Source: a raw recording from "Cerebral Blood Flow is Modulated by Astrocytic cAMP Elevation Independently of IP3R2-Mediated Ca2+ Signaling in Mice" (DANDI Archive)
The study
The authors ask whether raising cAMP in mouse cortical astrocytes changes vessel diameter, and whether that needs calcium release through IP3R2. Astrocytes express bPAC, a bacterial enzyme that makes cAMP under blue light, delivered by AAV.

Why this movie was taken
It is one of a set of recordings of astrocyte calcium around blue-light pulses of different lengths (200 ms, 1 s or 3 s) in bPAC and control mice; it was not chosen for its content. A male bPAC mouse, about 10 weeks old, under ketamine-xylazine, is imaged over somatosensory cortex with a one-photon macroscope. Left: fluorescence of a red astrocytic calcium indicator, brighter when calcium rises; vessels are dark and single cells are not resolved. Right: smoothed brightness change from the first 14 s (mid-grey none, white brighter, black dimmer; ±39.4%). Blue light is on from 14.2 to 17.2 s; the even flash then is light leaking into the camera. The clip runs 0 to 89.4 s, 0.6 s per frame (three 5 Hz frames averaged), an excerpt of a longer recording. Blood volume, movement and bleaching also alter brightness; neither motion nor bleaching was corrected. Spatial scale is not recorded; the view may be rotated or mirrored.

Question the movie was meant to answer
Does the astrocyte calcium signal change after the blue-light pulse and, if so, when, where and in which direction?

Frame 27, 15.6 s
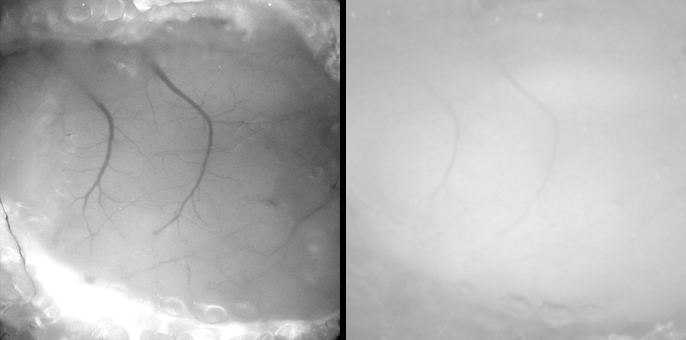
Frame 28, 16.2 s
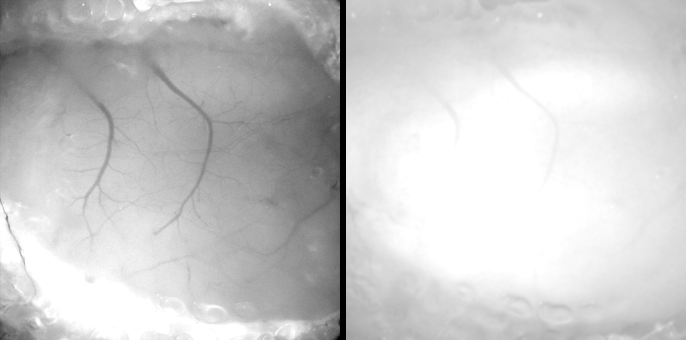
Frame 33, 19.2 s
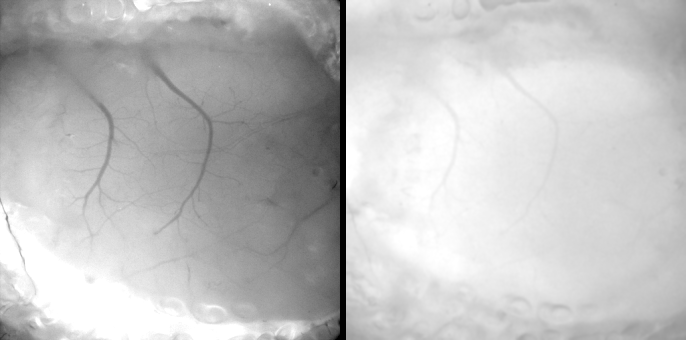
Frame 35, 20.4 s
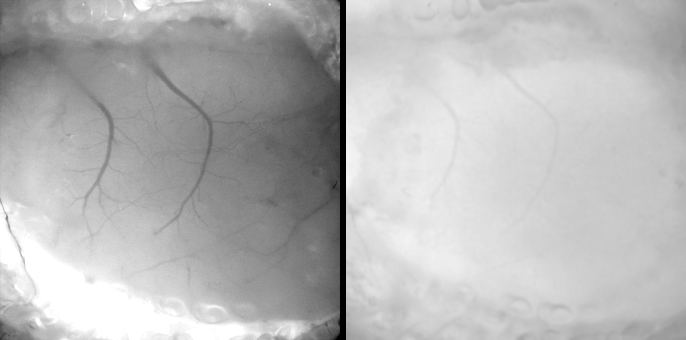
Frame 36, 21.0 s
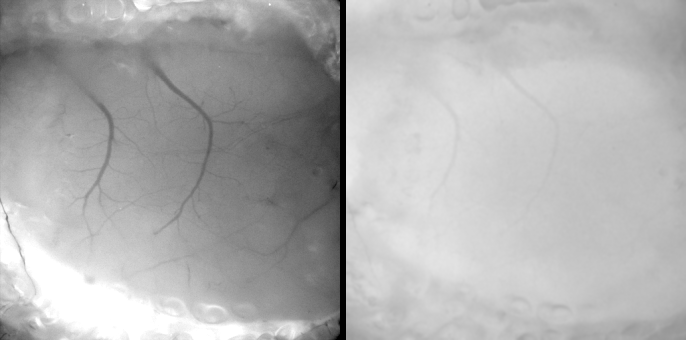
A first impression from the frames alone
The site of strongest response moves from central cortex to the smaller trunk's side, because central astrocytes appear to rise and recover earlier. Seen: at 15.6-16.2 s the brightest area is centred between and beyond the trunks; by 17.4-19.2 s it surrounds the smaller trunk and reaches the lower cortical edge, while the centre has dropped below the map's ceiling, and by 22.2 s the centre is the most recovered. The earlier notes put the centre's half-decay a second or so before the edges. Part of the early map is leak, which is itself stronger centrally, but the later difference is free of leak. Inference: cells given more blue light or expressing more bPAC may start sooner and shut off sooner, so dose could set timing as well as size. Alternatives are a slow outward relay between astrocytes, a local early rise in blood volume dimming the centre, or late scattered fluorescence at the edges.

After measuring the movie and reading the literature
Central astrocytes respond slightly before those at edges
In five of five recordings, from three fields of view, the astrocyte calcium glow triggered by blue light and cAMP rose up to about half a second earlier in the middle of the cortex than at its edges, and in four of five it also faded roughly half a second to two seconds earlier there; why is untested.

Blue light over cortex carrying bPAC in astrocytes raises the red calcium signal across the window. The first reader saw the brightest area slide from the centre towards the smaller trunk and proposed that central astrocytes start and stop sooner because they are driven harder.

The needed tests of that cause cannot be run: there is no blue-light map, expression map, randomised pulse order, haemoglobin channel or scale. Three results go against it. Shorter pulses gave larger, not smaller, peaks in both same-field pairs; leak brightness, the only stand-in for blue light, does not predict onset in one of three fields; and the post-peak decay order is reversed in rec_16129996.

The timing itself is real. After leak removal and scaling to each pixel's own peak, tissue between the trunks reaches half its rise at 16.12 s, peaks at 17.87 s and half-recovers at 21.71 s; at the lower right corner it is 16.42, 18.90 and 23.84 s. Independent pixel halves give the same map. Onset differences are below one 0.6 s frame and rely on interpolation, but averaging is the same everywhere and cannot make a regional lag. The hot spot's journey is less than it looks: leak displaced its early position, the change map was clipped, and the signal-weighted centre barely moves. A late left bias also occurs in other mice, so the small trunk is not the cause.

Central-first onset is seen in five of five bPAC movies, from three fields. Earlier central recovery is strong in three, moderate in one and weak in one. The control shows only leak. In the 200 ms movie light ends before calcium rises, and the gradient remains, so leak is not its source.

The cause is inferred. Relay would need probably millimetres per second (scale inferred), far above the 35 um/s wave quoted in PMC4468581. Blood volume cannot bring onset forward, though it may shape decay. Drive has some support: 200 ms rather than 3 s delays every pixel, and 1 s rather than 3 s leaves the earliest rise almost unchanged but delays peak and recovery; run-down could do the same. I put local drive at about 50% and edge tissue at 27%.

The source paper could not be opened; its record reports no regional timing. Earlier calcium in more strongly driven astrocytes, without a larger peak, is known for a Gq opsin (PMC8019746). What is left as new is a cAMP-driven, field-wide version including recovery. It mainly warns that region-averaged traces blur a graded response.

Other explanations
1. Regional difference in cells or tissue at the window edge (indicator level, depth, bone, slow component), without dose: about 27%. For: half-decay follows peak size (rho -0.84 in main) and the slow tail is larger on the left; leak does not predict timing in one field. Against: the pulse-length effect, if not run-down.

2. Outward relay between astrocytes: about 9%. For: concentric order; delayed calcium in receptor-negative cells (PMC8019746). Against: the 20% rise spreads over more than 120 px in about 0.25 s; if the field is a few mm (inferred, scale not recorded) this is mm/s, against 35 um/s for a calcium wave quoted in PMC4468581. A local contribution is not excluded.

3. Blood-volume dimming of the centre: about 8% as main cause, possible as a contributor to decay. For: 560 nm excitation is absorbed by haemoglobin; no reference channel. Against: it cannot bring the rise forward; vessel width in main was 0.955-1.015 of baseline from 18 s on, a weak test at about 6 px width with changing contrast; the control changed by less than about 1% over the response.

4. Leak, clipping, frame averaging, motion or bleaching as source of the gradient: about 5%. They do explain part of the early site in frames 27-28.

5. Scattered late fluorescence at the edges: about 1%. Scatter mixes courses and would shrink the difference.

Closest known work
Nearest: PMC8019746 (opened; passages only). Opto-alpha1AR mice, two-photon: onset and onset-to-peak times shorter in receptor-positive than receptor-negative astrocytes, peak amplitude similar; strong light gave delayed calcium in negative cells. Same: stronger drive goes with earlier astrocyte calcium without a larger peak. Left as new here: a cAMP-producing enzyme rather than a Gq receptor, and a field-wide map that includes recovery.

PMC4468581 (opened; passages only): ChR2 in astrocytes; blood-flow onset 0.7 s at the light focus, later with distance, apparent speed 0.8-1.1 mm/s. Same: centre-first order. Differs: blood flow, focal light.

PMC12440239 (opened; passages only): ChR2 slices; calcium latencies vary with stimulation paradigm. Differs: no map, and longer stimulation tended to lengthen latencies, the opposite direction to the pulse-length effect here.

PMC5544736 (opened; passages only): bPAC in HeLa cells; peak amplitude and duration of the cAMP signal depend on light duration. Differs: no calcium, not astrocytes.

PMC10487464 (opened; passages only): macroscope with blue LED (465 nm, about 2 x 2 mm) on thinned skull. Differs: Gq receptor, vessel diameter.

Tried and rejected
Single shared time course: rejected; rank 1 holds 99.3% of variance in main, but the residual is 7 times noise.
Right panel for timing in main: rejected because of its ceiling; left panel used. The 1 s and 200 ms movies needed the right panel, so clipped areas, including part of the centre, are masked.
Leak as the cause: rejected with the 200 ms movie and other leak estimates.
Leak map as a dose map: fails in one of three fields; control leak map rho -0.36 with main timing.
Peak size as a read-out of dose: fails, larger after shorter pulses.
Small trunk as the organising site: rejected; a late leftward shift also appears in the other bPAC movies, with other vessels.
Vessel dilation: none seen, weak test.
A check failed on a syntax error and was rerun as a check.

